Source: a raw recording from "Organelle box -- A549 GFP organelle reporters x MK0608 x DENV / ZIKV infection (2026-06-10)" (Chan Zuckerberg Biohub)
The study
Live A549 human lung adenocarcinoma cells carrying one GFP organelle marker and one mCherry virus reporter are imaged with or without dengue or Zika virus, and with MK-0608 (an inhibitor of viral genome replication) or its solvent DMSO.

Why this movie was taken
One of 16 fields of the Zika virus plus DMSO (vehicle) condition for this marker; fields of one well may overlap. Companion movies show infected cells with 30 uM MK-0608 and uninfected cells with either treatment. Top left: GFP-TOMM20, mitochondrial outer membrane. Top right: label-free phase, one plane. Bottom left: mCherry pAL17, a ZIKV translocation sensor; from general knowledge, not the record, such sensors are anchored in the endoplasmic reticulum and enter the nucleus once cut by the viral protease. Bottom right: merge, GFP green, mCherry magenta. Spinning-disk confocal, 0.352 µm per pixel. Four frames, at 0, 6, 12 and 18 h after the first; filming began a few hours after virus was added, exact delay and dose not given. Cells can move, divide or detach unseen between frames. GFP is a maximum projection that may not span the whole cell depth. Gamma 0.7, fixed contrast; bright parts can saturate. No bleaching, drift or focus correction.

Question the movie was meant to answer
Do the sensor's distribution, the mitochondria and the cells' appearance change over 18 h in virus-exposed, vehicle-treated cells, and if so in which cells and when?

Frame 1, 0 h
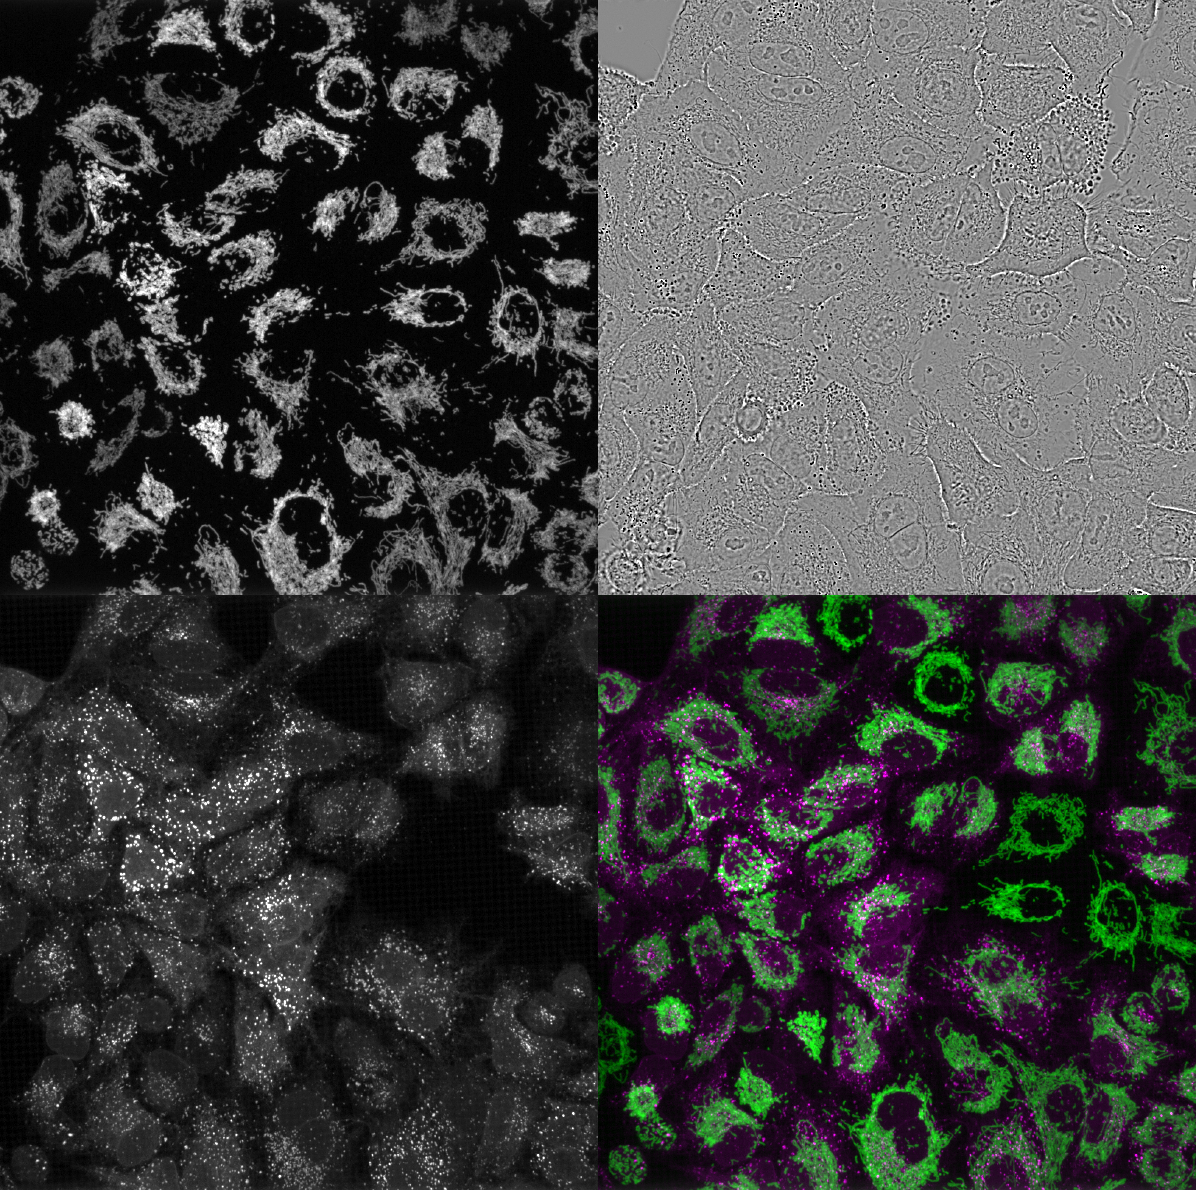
These A549 lung epithelial cells carry two readouts of Zika infection. GFP-TOMM20 outlines the mitochondria, which supply ATP, buffer calcium and host MAVS antiviral signalling. The pAL17 sensor should report viral protease: in other systems, Zika RNA is translated at the ER into a polyprotein, NS2B-NS3 cuts it, and the same protease would free an ER-anchored reporter to enter the nucleus. Replication then remodels ER membranes and can end in cell death. DMSO leaves the polymerase uninhibited, so the film asks which cells progress along this path.

At the start, most cells look healthy: they form a nearly continuous, flat sheet with clear nuclei and nucleoli, and their mitochondria spread as threads and short tubules around the nucleus. A few cells already have compact or rounded mitochondria, and some at the lower left are rounded in phase, which could reflect division, stress or poor attachment.

The sensor is a faint haze with bright cytoplasmic puncta, probably lysosomal or aggregated mCherry. Some nuclei are visible at about cytoplasmic brightness, but none stands out strongly, so there is no clear sign of widespread cleavage. Several cells with normal mitochondria show almost no sensor, so they could be infected without reporting it.

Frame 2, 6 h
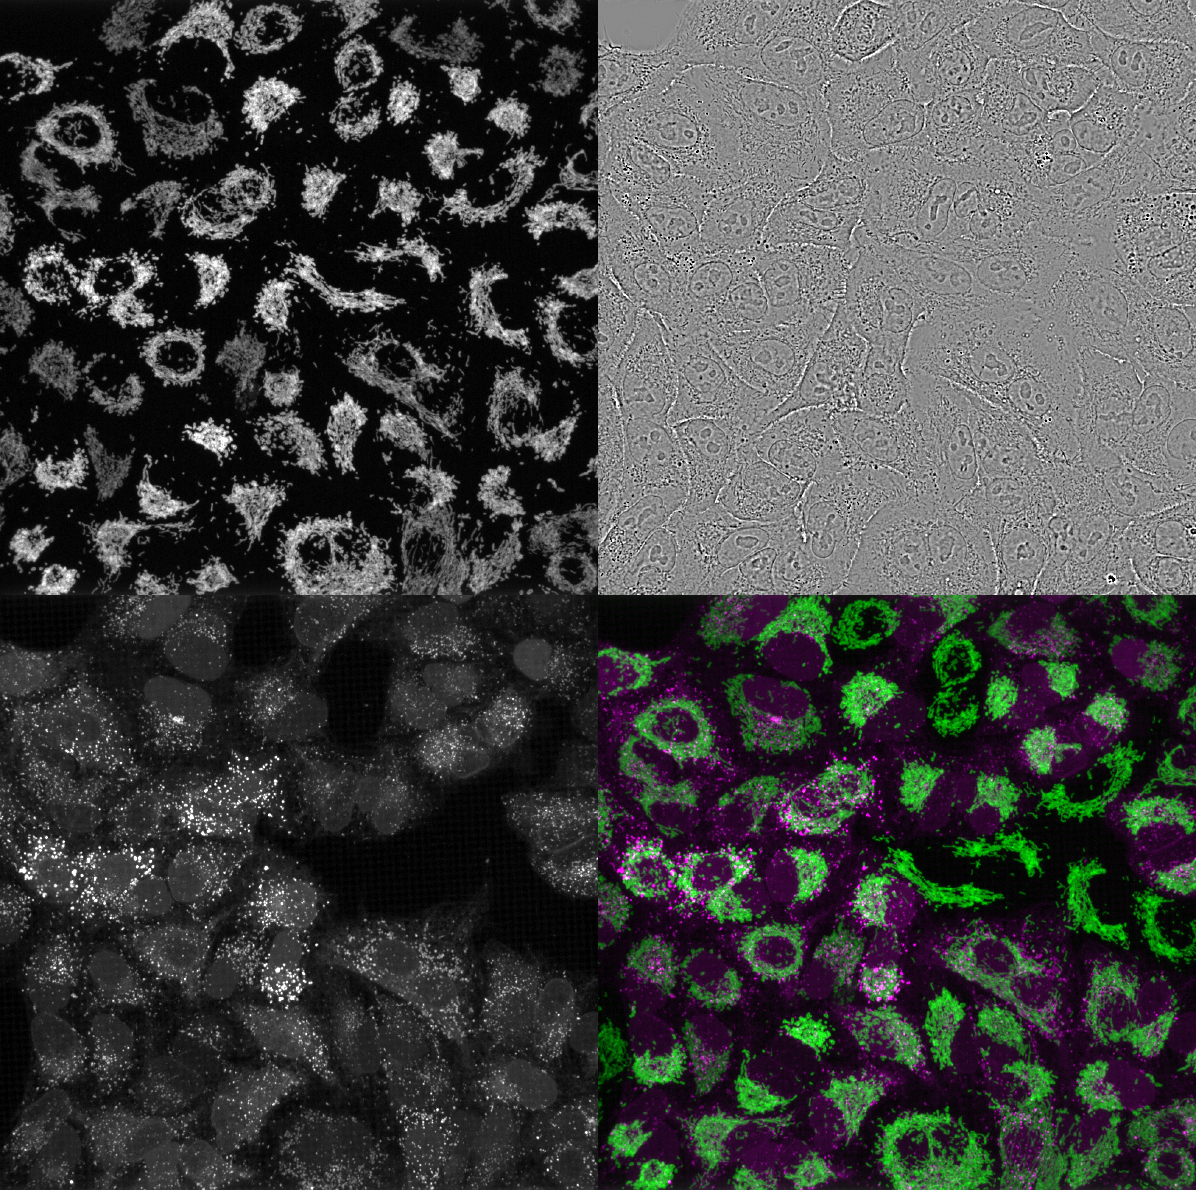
The first cells may be starting to cleave the sensor, but the sheet as a whole has barely moved. A few smooth oval nuclei now stand modestly above their cytoplasm, mostly in the upper part of the sheet with one or two toward the lower right, where none stood out at 0 h. This fits NS2B-NS3 releasing the reporter from the ER, and so viral polyprotein being made. In the typical cell the nucleus is still dimmer than the perinuclear cytoplasm (ratio about 0.8, from 0.7 at 0 h), and many cells keep mostly bright puncta.

Mitochondria are slightly shorter, with more separate rods and dots. Fission would explain this, whether driven by the virus or by stress. Compact clusters and crescents beside the nucleus are common, but the mitochondria occupy as much of each cell as at 0 h, and uninfected cells of this line also hold such clusters, so they are not by themselves a sign that replication membranes are pushing mitochondria aside. The cells with almost no sensor near the centre right keep longer threads, though their infection state is unreadable.

The sheet stays flat and joined and has spread over the gap at the upper right. No rounded cells remain at the lower left, so there is no widespread death; those cells may have respread, moved or detached.

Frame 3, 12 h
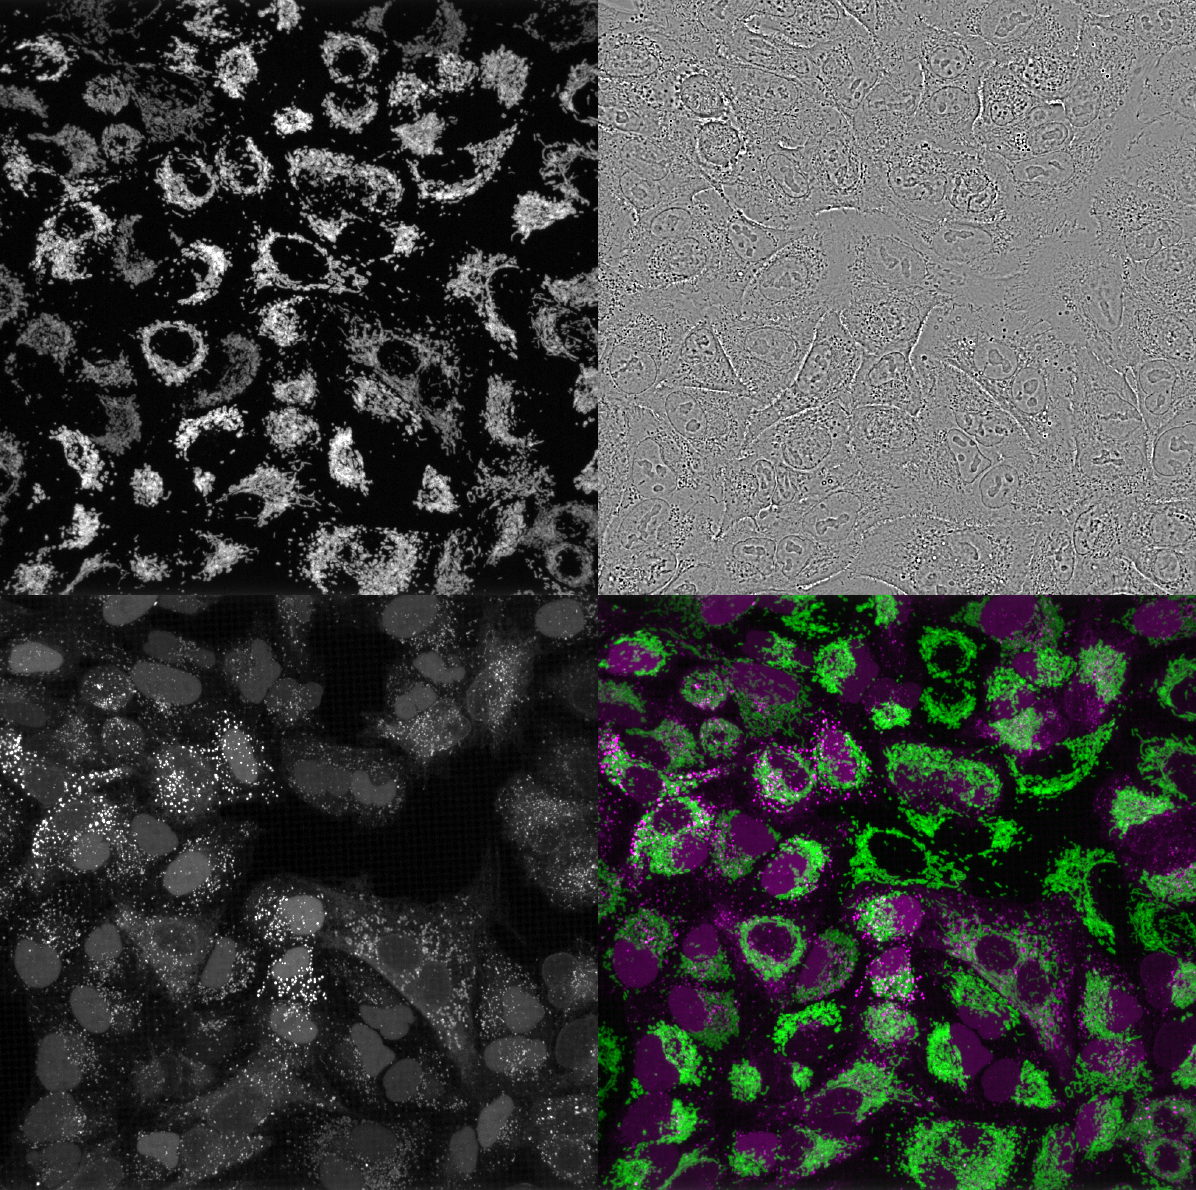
Viral protease activity has probably spread to more than half of the sensor-expressing cells. Their nuclei now stand clearly above a dimmer cytoplasm: the typical nucleus is about 1.6 times its perinuclear cytoplasm, from about 0.8 at 6 h. The cytoplasmic haze has fallen by roughly a quarter while nuclei brightened, which fits cut reporter moving from the ER into the nucleus, and the spread fits unchecked viral translation and replication. Bright puncta remain, so that pool is probably not released by cleavage. A sizeable minority has not converted: the large spread binucleate cell right of centre, a cell with ringed mitochondria left of centre, a spread cell low in the sheet, and groups at the right edge and lower right keep nuclei no brighter than their cytoplasm, suggesting late, weak or no infection.

Mitochondria have broken further into short rods and dots, many packed beside reporter-filled nuclei. Several of these nuclei are now notched, kidney-shaped or lobed rather than smooth ovals; a perinuclear viral compartment could be indenting them, though nothing here labels one. The nearly sensor-free cells near the centre have also lost their long parallel threads, forming shorter pieces and a loose perinuclear ring. They may be infected without reporting it, though stress or imaging could contribute.

The sheet remains largely flat and attached. Two compact, bright-edged neighbours at upper left could be recent daughters or stressed cells; widespread death is not evident.

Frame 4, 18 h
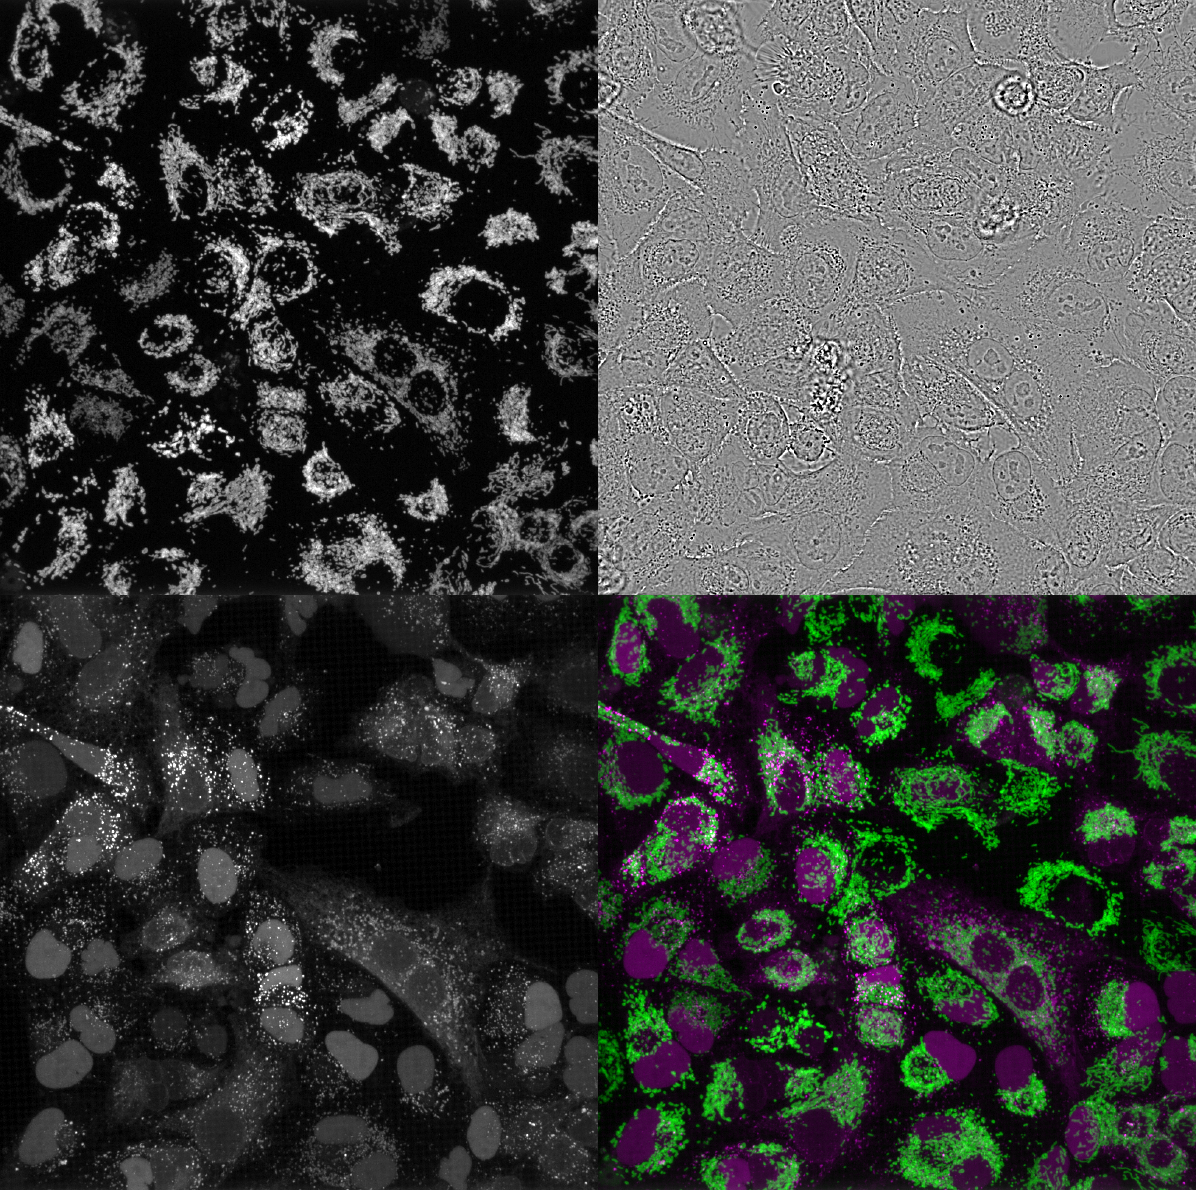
Infection is probably moving from protein production toward cell damage, but only in a minority of cells. Compact, granular, refractile bodies now sit on or among the flat cells at the top, upper right and left of centre. Several carry only a faint TOMM20 blur, so they are probably dying, lifted cells or their debris. Their earlier sensor state cannot be traced, so virus is a likely cause but not shown; mitosis could explain a round one.

Most sensor-bearing nuclei stay bright, some more so at lower right, and the cytoplasm around them dims further, so the typical nucleus is now about twice its perinuclear cytoplasm. Cleaved reporter therefore persists or still accumulates, while uncut reporter runs down. Several reporter-filled nuclei are notched or lobed. The large binucleate cell remains an exception, as do a few others.

Mitochondria stay fragmented around many nuclei. A few cells hold bright, swollen-looking clumps, but this is not a fresh response: what is probably the same cell left of centre has carried bright, rounded mitochondria since 0 h, now spread across two small compact neighbours that may be its daughters. The nearly sensor-free cells keep short pieces around their nuclei. A lower-right group retains longer tubules, and its nuclei have not filled with reporter, so in these cells intact mitochondria and an uncut sensor go together. Two other small neighbours left of centre, where the cell with ringed mitochondria lay, are also probably daughters; their nuclei lack strong sensor signal. The sheet mostly survives at 18 h.

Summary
In related systems, Zika RNA is translated at the ER, NS2B-NS3 protease cuts the polyprotein, and viral replication reshapes nearby membranes. Here the pAL17 sensor should report that protease by releasing mCherry into nuclei, as a similar ER-anchored sensor does in flavivirus-infected cells (PMC9640912). At 0 h, most A549 cells were flat, with spread mitochondria and no clear nuclear sensor signal. At 6 h only a few nuclei stood modestly above their cytoplasm, and mitochondria were slightly shorter. By 12 h, more than half of sensor-expressing cells had clearly bright nuclei over a dimmer cytoplasm, consistent with infection and polyprotein processing; mitochondria were shorter still, and several nuclei were notched or lobed. At 18 h, nuclei remained bright and cytoplasm dimmed further; mitochondria stayed fragmented. A few compact, refractile bodies had appeared, probably dying or lifted cells, yet most of the sheet stayed attached. Protease reporting therefore came before any clear sign of virus-linked cell loss, which remained limited.

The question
Largely yes for the sensor. The typical nucleus goes from about 0.7 times its perinuclear cytoplasm at 0 h to 0.8, 1.6 and 2.0 at 6, 12 and 18 h, so the main shift falls between 6 and 12 h. The large binucleate cell and several others do not convert. Two uninfected fields, one with DMSO and one with MK-0608, show no comparable rise, and a second field of this well repeats it. In one infected MK-0608 field few nuclei are bright at 12 h but many are at 18 h, and a second shows fewer; the inhibitor seems to delay the signal rather than abolish it. Mitochondria shorten from 6 h in both vehicle-treated infected fields but keep their length and shape in the uninfected and MK-0608 fields examined, which favours infection over crowding or imaging, although each condition is a single well. Clusters and crescents also occur in uninfected cells and are not specific. Refractile bodies appear late, at 18 h, and were also seen in the second field of this well but not in the uninfected or MK-0608 fields examined. Six-hour gaps prevent tracing most cells or timing onset.

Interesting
1. The large binucleate cell expresses sensor yet keeps its nuclei no brighter than its cytoplasm through 18 h, and a lower-right group without nuclear reporter keeps longer mitochondria. These cells may have escaped or restricted infection, or their sensor may be uncleavable. The non-response is fairly certain, its cause unknown. Staining for NS3 and viral RNA after filming would tell.

2. A cell left of centre with ringed mitochondria and weak nuclear sensor at 12 h is probably replaced by two daughters at 18 h. Non-converting cells may keep dividing while infected cells arrest. Confidence is low from one case. Filming every 10 minutes with a cell-cycle reporter would test it.

3. Several reporter-filled nuclei look notched or lobed at 12 and 18 h, often with mitochondria crowded to one side. In other cells Zika gathers ER into a perinuclear replication compartment (PMC10754076), which could push on both. But uninfected cells also crowd mitochondria to one side, and another field of this well already held some lobed nuclei at 0 h. Confidence is moderate for the nuclear shapes, low for the cause. Staining dsRNA and ER, with nuclear shape measured against uninfected cells, would test it.

